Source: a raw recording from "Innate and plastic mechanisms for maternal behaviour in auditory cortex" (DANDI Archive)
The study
The authors image calcium in excitatory or inhibitory neurons of the auditory cortex of female mice while playing pure tones, recorded pup distress calls, or calls morphed in tempo. They ask how much of the cortex's sensitivity to pup calls is innate, and how experience with pups and oxytocin shape it.

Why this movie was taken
NV32 (C57BL/6) is a virgin female co-housed with a mother and litter, tested for pup retrieval every 12 h and imaged at several stages; here, 48 h after she first retrieved pups. Pure tones in half-octave steps were played, but their times are not stored. The single grey panel is in vivo two-photon imaging of a calcium indicator (type not recorded) in excitatory neurons; a cell brightens as calcium rises with firing. Frames are about 0.26 s apart (3.9 Hz), and the clip lasts 59 s, from late in a 1450-frame recording. It is a 3-frame running mean (0.8 s), lightly smoothed, with fixed contrast; motion and bleaching are not corrected. Brief events are blurred. Scale and orientation are unknown.

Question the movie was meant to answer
Which neurons, if any, change brightness during the tone session, when, and do they change together or separately?

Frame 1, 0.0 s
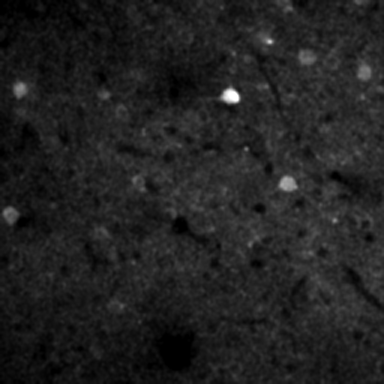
Excitatory neurons of the auditory cortex, probably in the upper layers, are embedded here in a mesh of their own dendrites and axons, the neuropil, which gives the faint glow between cell bodies. Capillaries and larger vessels carry no indicator and cross it as dark channels and spots. When a neuron fires, calcium enters through voltage-gated channels and the indicator brightens, then fades as calcium is pumped out and buffered. In other cortical imaging with GCaMP6s, the signal halves in about 0.4 to 1.8 s, more slowly with viral expression (PMC4177405). In other auditory cortex recordings, neighbouring neurons often prefer different tone frequencies (PMC7269667), and in awake rats a sound strongly drives less than 5% of neurons at any instant (PMC2214813). The session asks which cells respond to tones in this virgin female, 48 h after she first retrieved pups.

At this moment most of the population looks quiet: many somata are barely brighter than neuropil, some appearing as faint rings because the indicator is largely kept out of the nucleus. One neuron is far brighter, with a thin process leaving its soma, and a handful of others are moderately bright. Several of these are filled throughout, which suggests indicator has entered the nucleus, often a sign of heavy expression. One frame cannot separate that from recent firing; a rise and decay over the coming seconds would indicate activity, while steady brightness would favour high baseline indicator or sustained calcium.

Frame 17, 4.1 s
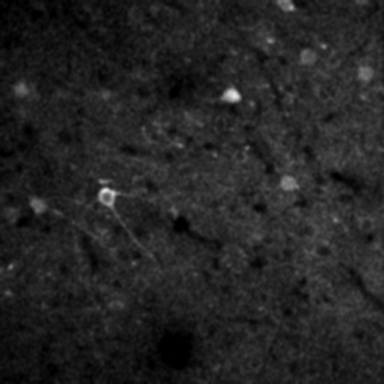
Individual excitatory neurons fire one after another, mostly separately, while the wider population stays quiet. The neuron above the large vessel flares by 0.8 s and has largely faded by 2.0 s, a short burst followed by calcium clearance. A cell at the field's edge brightens by 1.3 s and stays up. Thin stretches of neurite and small spots then light up for a second or two without a matching bright soma, so most of their parent cells probably lie outside this plane.

By 4.1 s a previously faint neuron shines as a ring with a dark nucleus, its processes lit too, probably because action potentials spread back into the dendrites. A nearby neuron and its long process brighten in the same interval, which could reflect shared input or coincidence. Vessels hold their outlines, arguing against a focus shift.

Two filled cells near one side dim over seconds, so some of their initial brightness was probably decaying calcium. The brightest neuron behaves the same way: part of its soma sits at display saturation until about 3.3 s, which hides the early decline, yet it has lost almost a third of its brightness by 4.1 s.

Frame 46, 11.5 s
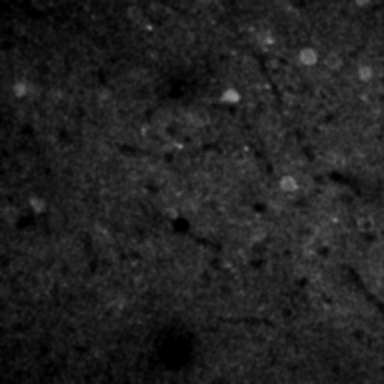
The active pair fires a second time, then returns toward baseline while others take over, so firing stays sparse and mostly staggered. The ring-shaped neuron dips by 4.6 s, then climbs above its first peak at about 5.6–6.1 s, a second burst rather than one slow transient, and fades almost to neuropil by 10.2 s. Its dendrite falls to little more than half its peak by 6.4 s while the soma has barely dimmed, probably because thin neurites, with more membrane per volume, clear calcium faster. Its dark centre fills in by 6.7 s, perhaps because nuclear calcium lags behind cytoplasmic calcium and some indicator is nuclear after all. Its neighbour peaks around 5.4 s and dims alongside it, consistent with shared input, but rises again alone near 9.2 s, so the two are not locked together.

A rounded neuron on the other side brightens around 5.4 s, more strongly at 7.7 s and again at 10.2 s, suggesting repeated bursts; without tone times, evoked and spontaneous firing cannot be separated. A spot near a vessel flashes at 7.7 s without an evident soma, probably a neurite crossing the plane. The initially brightest neuron keeps dimming, with a time constant of several seconds, so falling calcium probably contributed to its brightness.

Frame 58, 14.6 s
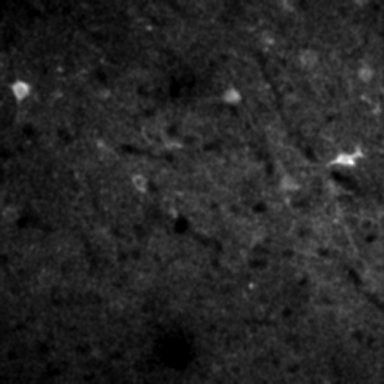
The population goes from a lull to near-simultaneous firing in a few widely separated neurons. Through 13.6 s the filled cells mostly fade or hold steady, and only small neurite spots flicker. A cell beside a vessel shows faintly at 14.1 s, and by 14.6 s its angular soma and processes are the brightest in view. By then a neuron at the opposite edge and a ring-shaped one between them have also brightened, and fine neurites stand out across the field.

That overlap departs from the staggered firing seen so far. A shared input, such as a tone or an internally generated network event, could drive it, with action potentials carrying calcium into dendrites; most cells still do not join.

Brain movement is a competing explanation: two filled cells blur and a thin vessel fades as the others appear, so a slight focus shift may contribute. Calcium decay while the vessels stay sharp would favour firing.

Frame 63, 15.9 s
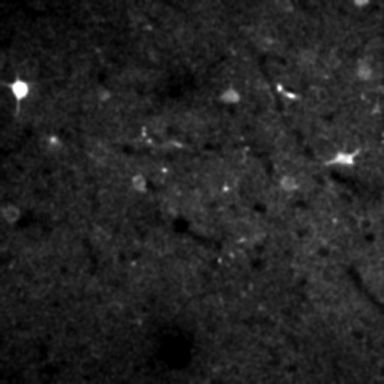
The network event continues, but its members now diverge, so a shared onset does not mean shared firing. The neuron at the far edge keeps gaining calcium, climbing to display saturation by about 15.4 s with its processes lit, as sustained or repeated spiking would do. The ring-shaped neuron peaks near 15.1 s, then fades while its dark centre fills in, again consistent with nuclear calcium lagging. The angular neuron stays bright, but the fine neurites near it fade by 15.9 s, supporting faster clearance in thin processes.

Small clusters of spots appear from 15.1 s, probably active boutons or neurites crossing the plane. A short segment beside a vessel starts at 15.4 s and keeps brightening, and a spot and an edge soma follow, so recruitment is partly staggered.

The filled cells regain sharp outlines, so the focus probably shifts back, which could reveal some spots and hide some neurites. The edge neuron's progressive rise is harder to explain by movement alone.

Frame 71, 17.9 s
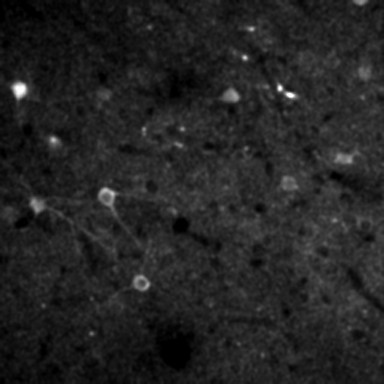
The earlier network event winds down and a local group fires: the pair that burst together around 4–6 s rises again, now joined by a third neuron. The ring-shaped neuron of the network event sinks almost into the neuropil by 16.9 s. The angular neuron fades between 16.9 and 17.9 s, and the saturated edge neuron loses its bright processes before its soma dims, again fitting faster clearance in thin neurites. The segment beside the vessel stays bright.

The two returning neurons, the ring first seen at 4.1 s and its neighbour beside a small vessel, start up together by 17.4 s and are clear by 17.7 s. The third, a ring nearer the large vessel that stayed quiet during their first bout, is still faint then and catches up by 17.9 s. Dark nuclei in two suggest calcium has so far risen mainly in the cytoplasm, and lit dendrites fit back-propagating spikes. The same pair starting together twice makes shared input, from a tone or spontaneous network activity, more plausible than one overlap could, but the running mean blurs exact order. Two distant neurite spots brighten too.

A fine vessel becomes clearer by 17.2 s, so focus may drift slightly, but vessels and filled cells barely change while the trio appears, favouring firing.

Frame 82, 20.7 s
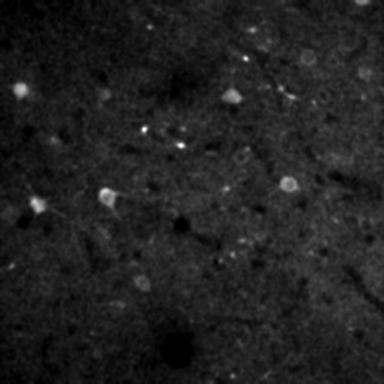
The trio separates after its shared onset, but its members fire a second time at overlapping moments. The ring nearest the large vessel peaks around 18.4 s, falls to less than half by 19.5 s, makes a small second rise near 20 s and is faint by 20.7 s. Its two partners dip slightly by about 19 s and then climb above their first peaks by 20.5 s, which calcium clearing slowly from the soma could not do, so they probably kept spiking. Their dendrites are dimmer than at the first burst but remain partly lit. The dark nucleus of one partner fills in, again consistent with delayed nuclear calcium.

The earlier active cells keep recovering: the saturated edge neuron dims, the angular neuron sinks almost into neuropil, and the segment beside the vessel fades.

By 20.7 s a neuron across the field has brightened clearly, and two neurite spots flash together, perhaps belonging to one process. A faint ring also appears elsewhere, and small spots emerge from about 19.7 s. Slight movement near 19.5 s could reveal the faintest of these, but the stronger rises beside largely stable vessels favour new firing.

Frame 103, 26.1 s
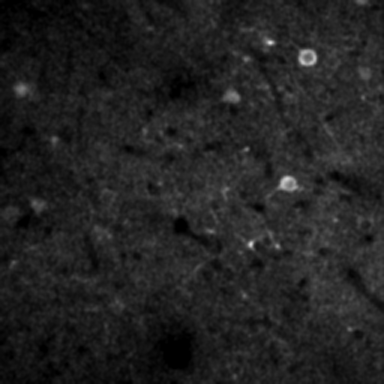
The network passes through a lull and then a pair of ring-shaped neurons fires again. The trio's two remaining partners decline together after 21.0 s, the ringed one dropping to less than half by 22.5 s while the filled one fades over several seconds. The paired neurite spots decay in step, as branches of one cell or of co-active cells would. During this decline the angular neuron beside the large vessel, a leader of the 14.6 s event, flares alone at 22.5 s, and a small soma peaks near 23.6 s, so recruitment stays staggered.

The two rings across the field rise twice. The lower peaks at 21.0 s and the upper, fainter, at about 21.6 s; both sink, then after 25.3 s they brighten together far more strongly by 26.1 s, with several neurite spots. The lower regains lit dendrites, which suggests a fresh burst. The first time their rises are staggered, the second time they are nearly synchronous; tone or spontaneous network input could drive both.

A fine vessel sharpens near 21 s and one filled cell blurs later, so focus drift may help reveal the upper ring's faint first rise; it hardly explains the strong second one.

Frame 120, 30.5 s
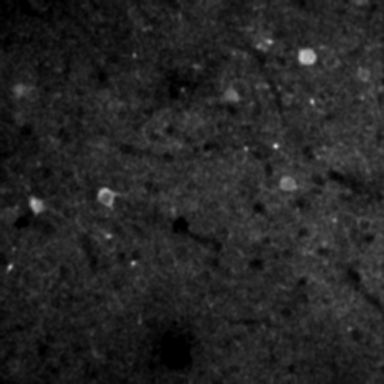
The two co-active rings diverge, and after a brief lull the local pair that fired around 4–6 s and again from 17.7 s fires a third time. The upper ring keeps gaining calcium, its rim at display saturation by about 26.6 s and most of its soma by 27.6 s, with a process still lit, as continued spiking would do, then dims slowly. Its partner is already fading by 26.9 s and has lost its bright dendrites, so its burst was probably shorter. Both dark centres fill in and stay nearly level with the cytoplasm as the cells decay, again consistent with nuclear calcium lagging and clearing slowly.

Fine neurites near the large vessel light up at 26.9–27.6 s and fade by 28.9 s without an evident soma. Then the pair's filled member, beside a small vessel, starts brightening by 28.9 s and is still rising at 30.5 s. Its ring-shaped partner jumps from near neuropil level between 28.9 and 29.7 s, alongside long thin neurites that soon fade. Three near-coincident bouts in the same two cells strengthen the case for shared tone or spontaneous input, though their rises are staggered. Scattered bright spots at 30.5 s are probably boutons or neurites crossing the plane.

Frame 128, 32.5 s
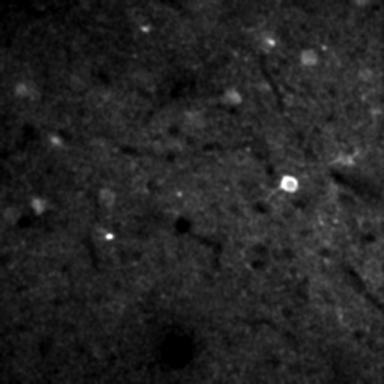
The local pair recovers, and two distant neurons fire nearly together at the end. The pair's ringed cell fades over about two seconds from 30.5 s, while its partner beside the small vessel holds until about 31.7 s, with a thin process lit from it toward a spot that saturates by 31.0 s and stays bright. That spot may be a bouton or dendritic swelling on the same process, or part of another cell. The trio's third ring, nearer the large vessel, brightens faintly around 31.5 s, so it joins this bout late and weakly. The small soma near one side also makes a brief rise by 32.0 s.

Across the field, the lower partner of the 26.1 s ring pair starts up by 31.5–31.7 s, then flares at 32.5 s with a process lit. Its rim now outshines its centre, fitting fresh cytoplasmic calcium ahead of nuclear. The angular, branched neuron beside the nearby vessel, active at 14.6 and 22.5 s, brightens at 32.5 s too, so shared input is plausible for the second step. The upper ring keeps dimming, so the earlier pairing is not repeated.

A fine vessel sharpens, so focus drift may reveal some faint spots, but it hardly explains the filled neuron's abrupt jump.

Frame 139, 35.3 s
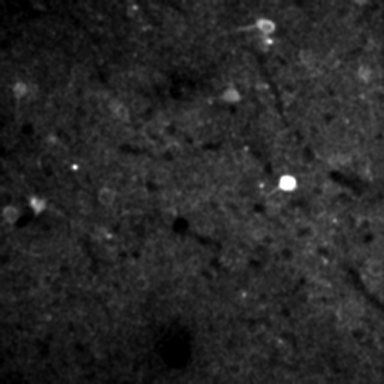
The near-synchronous pair from 32.5 s now diverges, and another group starts firing as it decays. The filled neuron climbs to display saturation by 33.0 s and stays there, hiding both its true peak and any nuclear lag. Its process is brightest at 33.0–33.5 s and then dims, so its spiking is probably waning while somatic calcium clears slowly. The branched neuron peaks at 33.0 s and sinks almost into neuropil by 35.3 s, suggesting a shorter burst. The upper ring also fades nearly to neuropil without rejoining its former partner.

The saturated spot across the field decays over about two seconds, while another appears by 34.8 s and intensifies, probably a bouton or neurite crossing the plane. Between 34.8 and 35.3 s, a previously indistinct neuron flares as a dark-centred ring with a long process lit, fitting fresh cytoplasmic calcium and back-propagating spikes. A bright spot right beside it stays steady, favouring firing over focus drift. A distant cell beside a vessel brightens too, perhaps through shared input.

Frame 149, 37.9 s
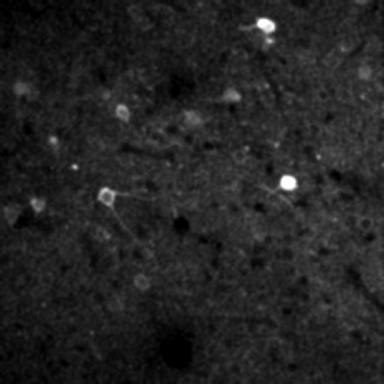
The ring-shaped neuron that began firing at 35.3 s keeps accumulating calcium while others join, ending with two members of the local trio. Its soma reaches display saturation by about 35.8 s, which hides any nuclear filling. Its process remains lit but shows a shorter bright stretch by 37.9 s, probably because its spiking is waning. The cell beside the distant vessel dims instead, so any shared input did not produce a shared time course.

A small soma brightens gradually from about 36 s, then a dark-centred neuron rises abruptly by 37.1 s and starts to fade by 37.9 s. Between 37.4 and 37.9 s the trio's ring-shaped neuron jumps from near neuropil level, with two dendrites lit, as fresh spikes spreading back from the soma would do. The faint ring nearer the large vessel that appears alongside it is the trio's third member, so weak co-activation is likely. Their filled partner has barely begun to rise.

The long-saturated filled neuron's process is modestly relit from about 35.6 s, and thin processes stand out around it at 37.9 s, suggesting renewed firing. A thin vessel fades at that moment, so a focus shift may help reveal those processes; it explains the trio's paired rise less well.

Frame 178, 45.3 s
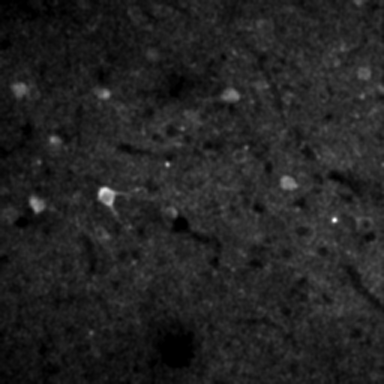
Some cells recover while others fire again, so the lull is only partial. The two saturated neurons clear calcium over several seconds: the long-saturated filled cell falls below saturation by about 40 s and settles at a moderate level, while the ring that fired from 35.3 s is almost neuropil by 44.0 s.

The trio's bout continues at first: its ring-shaped neuron and filled partner peak together at about 38.4 s, while the third ring is brightest near 38.1 s and gone by 39.2 s. The ring-shaped neuron then holds a plateau until 43 s, which implies continued firing; its dendrites fade while its dark nucleus fills in. It dips near 44.3 s and brightens again by 45.3 s with dendrites lit, another burst.

The dark-centred neuron fades until about 38.7 s, then fires a second burst stronger than its first, peaking near 40 s. The small soma peaks around 41.5–42.8 s as that cell fades, and another cell nearby brightens by 44.0 s, so these rises are staggered. A spot across the field saturates by about 41.2 s and shrinks by 45.3 s, probably a bouton or neurite.

Fine vessels sharpen by 39.2 s, so focus may drift slightly, but the trio's matched rises favour firing.

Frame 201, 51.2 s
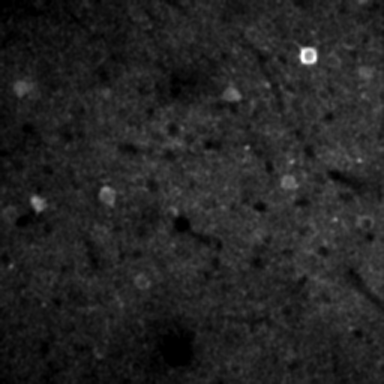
Two members of the local trio fire in near-matching bursts, then a distant neuron takes over. The ring-shaped neuron first seen at 4.1 s peaks around 46.7 s with dendrites lit, while the ring nearer the large vessel, which joined it at 17.9 and 37.9 s, emerges from neuropil and brightens through 47.4 s. Both are weaker at 49.2 s, brighten together at about 50 s, and decline by 51.2 s. Repeated pairing makes shared input more plausible than a single overlap could. The trio's filled member holds a moderate, nearly level signal throughout, so it does not follow these two bursts. The ring-shaped cell's dark centre has again filled in as its dendrites fade, consistent with lagging nuclear calcium.

Across the field the upper ring of the 26.1 s pair, near neuropil level for the preceding ten seconds, fires again, this time without its former partner: its dark-centred ring appears by 49.2 s, holds at modest brightness, then reaches display saturation at 51.2 s with a short process lit, probably from weak firing followed by a stronger burst. The saturated spot decays by 48.1 s, and two small somata fade.

The tissue shifts slightly from about 48 s, so part of the pair's dip may be movement; the upper ring's later surge beside little-changed filled cells favours firing.

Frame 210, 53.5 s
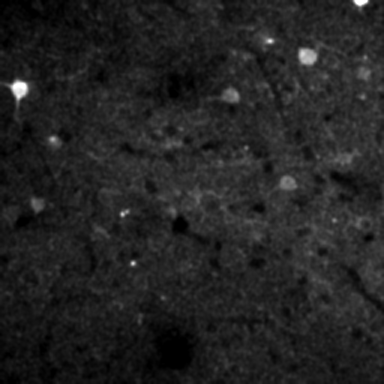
The network passes from the paired bursts to a widely separated event that recruits many of the same cells as the one at 14.6–16 s. The two trio members fade together almost into neuropil by 52.7 s, adding to the case for shared input. Across the field, the saturated upper ring's dark centre fills in by 52.2–52.7 s, and the soma then dims evenly to below saturation by 53.5 s, again as if nuclear calcium lags behind a waning burst.

The edge neuron that saturated during the earlier event starts rising at 52.7 s and saturates by 53.3 s with its dendrites lit, fitting strong, back-propagating spikes. The soma cut by the field's edge, also active then, saturates in the same interval. The angular neuron beside the large vessel follows from about 53.2 s but only weakly, and the small soma rises at 53.5 s. The ring that joined them the first time stays silent. Two recurrences of most of one scattered group make a common drive, tone or spontaneous, more likely than chance overlap.

Paired spots, probably boutons or neurites, appear earlier, at 52.2 s. Fine neurites emerge across the field around 53.3 s, and a focus shift may contribute to those; it hardly explains the two saturating somata.

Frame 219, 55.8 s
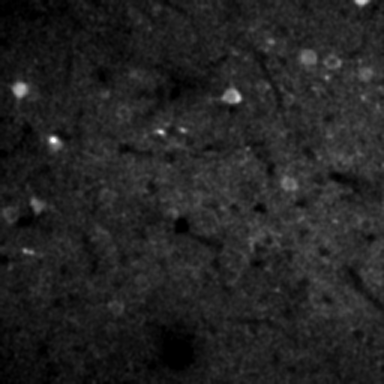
The near-synchronous event winds down at different rates while other neurons start firing, so recruitment remains sparse and staggered. The edge neuron that saturated at 53.3 s loses most of its dendritic signal by about 54.8 s, and its soma falls below saturation after 54.0 s, again fitting faster clearance in thin neurites. The soma cut by the field's edge stays at or near saturation until about 55 s; longer firing could do this, but a higher peak hidden by saturation could too. The earlier paired spots vanish by about 55.0 s.

From 55.0 s the mid-field filled neuron that was brightest at the start of the clip climbs by about half, its rim outshining its centre by 55.6–55.8 s, as fresh cytoplasmic calcium would do. So this cell still fires, over a baseline that had been nearly steady. The small soma below the fading edge neuron, which had risen with it at 53.5 s, brightens again over the same second, and two new spots, probably boutons or neurites, flare together by 55.8 s. Shared input is possible.

Faint rings appear from 54.8 s, one beside the former saturated ring, as some vessel outlines change. A focus shift may reveal them, but it explains the filled neuron's steady climb less well.

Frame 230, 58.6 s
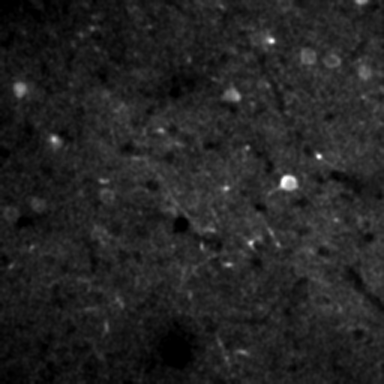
Recruitment stays sparse to the end of the clip, passing from a brief pair of neurons to one strongly firing cell. Two ring-shaped neurons at or near neuropil level brighten together by 56.3 s, then sink to less than half their peaks by about 58.1 s. The lower, with processes lit, is the trio's ring-shaped neuron, and the upper is the dark-centred cell active around 37–41 s. The trio's other two members do not rise with it, so its partners change from bout to bout. Their matched short bursts suggest shared input, though tone-evoked and spontaneous drive cannot be separated. Meanwhile the mid-field filled neuron fades and the paired spots decay.

A moderately bright neuron nearer the large vessels, the one saturated from 32.5 s, changes little until 56.8 s, then saturates at its rim by 57.3 s with a dendrite lit, as a strong spike burst would do. Its paler centre fills in as the dendrite loses two-thirds of its signal by 58.6 s while the soma loses under a fifth, again fitting delayed nuclear calcium and faster clearance in thin processes.

Neurite segments and spots light up from 57.3 s, first around that neuron and by 58.6 s more widely, probably active processes of cells outside the plane. Some vessel outlines change too, so a focus shift may reveal some of them; it hardly explains the saturating soma.

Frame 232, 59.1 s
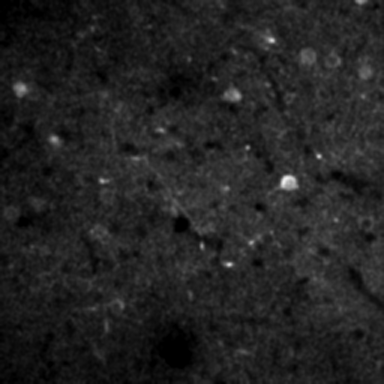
The network winds down from its last strong burst as the clip ends, with calcium leaving thin processes faster than somata, while other processes light up in turn. The strongly firing neuron's dendrite fades further by 59.1 s, while its soma dims by about a tenth. Its centre has drawn nearly level with its rim, so nuclear calcium has almost caught up with the cytoplasm.

Several neurites near that neuron fade within half a second, including the oblique segment below it and a spot beside it. Others move the opposite way: a long thin process running to the central vessel brightens, one spot holds, and the neuron above the large vessel that flared at 0.8 s reappears faintly with its neurites lit. These staggered rises and falls fit separate firing better than a single focus shift, although slight focus drift could still change the faintest of them.

Over the clip, a changing minority of neurons fires, with recurring near-synchronous groups: a local trio in varying pairs, and a widely scattered set around 14–16 and 53 s. Without tone times, none can be called tone-evoked.

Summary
Excitatory neurons of the auditory cortex, in a faint neuropil crossed by dark vessels, signal firing through calcium. Spikes admit calcium, the indicator brightens, and clearance dims it over one to several seconds, sooner in thin neurites than in somata.

A changing minority fires while most cells stay quiet, but the same cells return. A local trio is active in varying combinations: two members at 4–6 s, all three from 17.7 s, two again at 29–31 s with the third faint, all three around 38 s (the third weakly), two at 46–47 and 50 s, and one alone at 56.5 s. A widely separated group fires at 14.3–16 s and most of it again at 52.7–54 s. Two rings across the field fire together at 26.1 s and separately later: the lower from 32.5 and 57.3 s, the upper at 51.2 s.

The neuron brightest at 0.0 s dims with a time constant of about 6 s to a moderate level, suggesting decaying calcium over a high indicator baseline, and brightens briefly again at 55–56 s.

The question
The movie answers this partly. About twenty somata change brightness, at many different times. The whole population never brightens together, but small groups do, and some recur with overlapping membership: steep rises in the trio's main pair, and in the edge neuron with the soma cut by the field's edge, coincide better than when one trace is shifted in time. Co-active cells often decay differently, so a shared onset does not give a shared time course. Saturation hides the peaks of the strongest cells. Focus probably shifts slightly near 15 s, and faint rings and spots are the least certain changes. The running mean blurs exact order, and without tone times the movie cannot show which events were tone-evoked.

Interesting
1. The trio's ring-shaped neuron fires in at least six bouts, joined in four by its filled neighbour and in several by the ring nearer the large vessel. They probably share input, with flexible membership. Confidence is moderate that they co-fire, low for the cause. Test: motion-corrected correlations across all 1450 frames against shuffled data, separating tone and silent periods.

2. The edge neuron, the edge soma, the angular neuron and the small soma rise within about two seconds of each other at both 14–16 s and 53 s, far apart in the field. In awake mice, sound-evoked groups differ from those in ongoing activity (PMC9534770), so timed tones could tell which this is. Confidence is moderate to low, with only two events and a weak second response in the angular neuron. Test: align the group to repeated tones and to silence.

3. Bright rims precede filled centres, even in the trio's ring, which is mostly unsaturated (around 38.1–38.7 s the rim falls while the centre still rises). Nuclear calcium may lag by a fraction of a second, which could matter for activity-dependent gene expression. In cultured hippocampal neurons calcium crosses the nuclear envelope without measurable delay (PMC1950097), so slow diffusion of calcium or indicator, or averaging across depth, may explain the lag. Confidence is moderate for the pattern, low for the cause. Test: faster unsaturated imaging with a nuclear-targeted indicator.

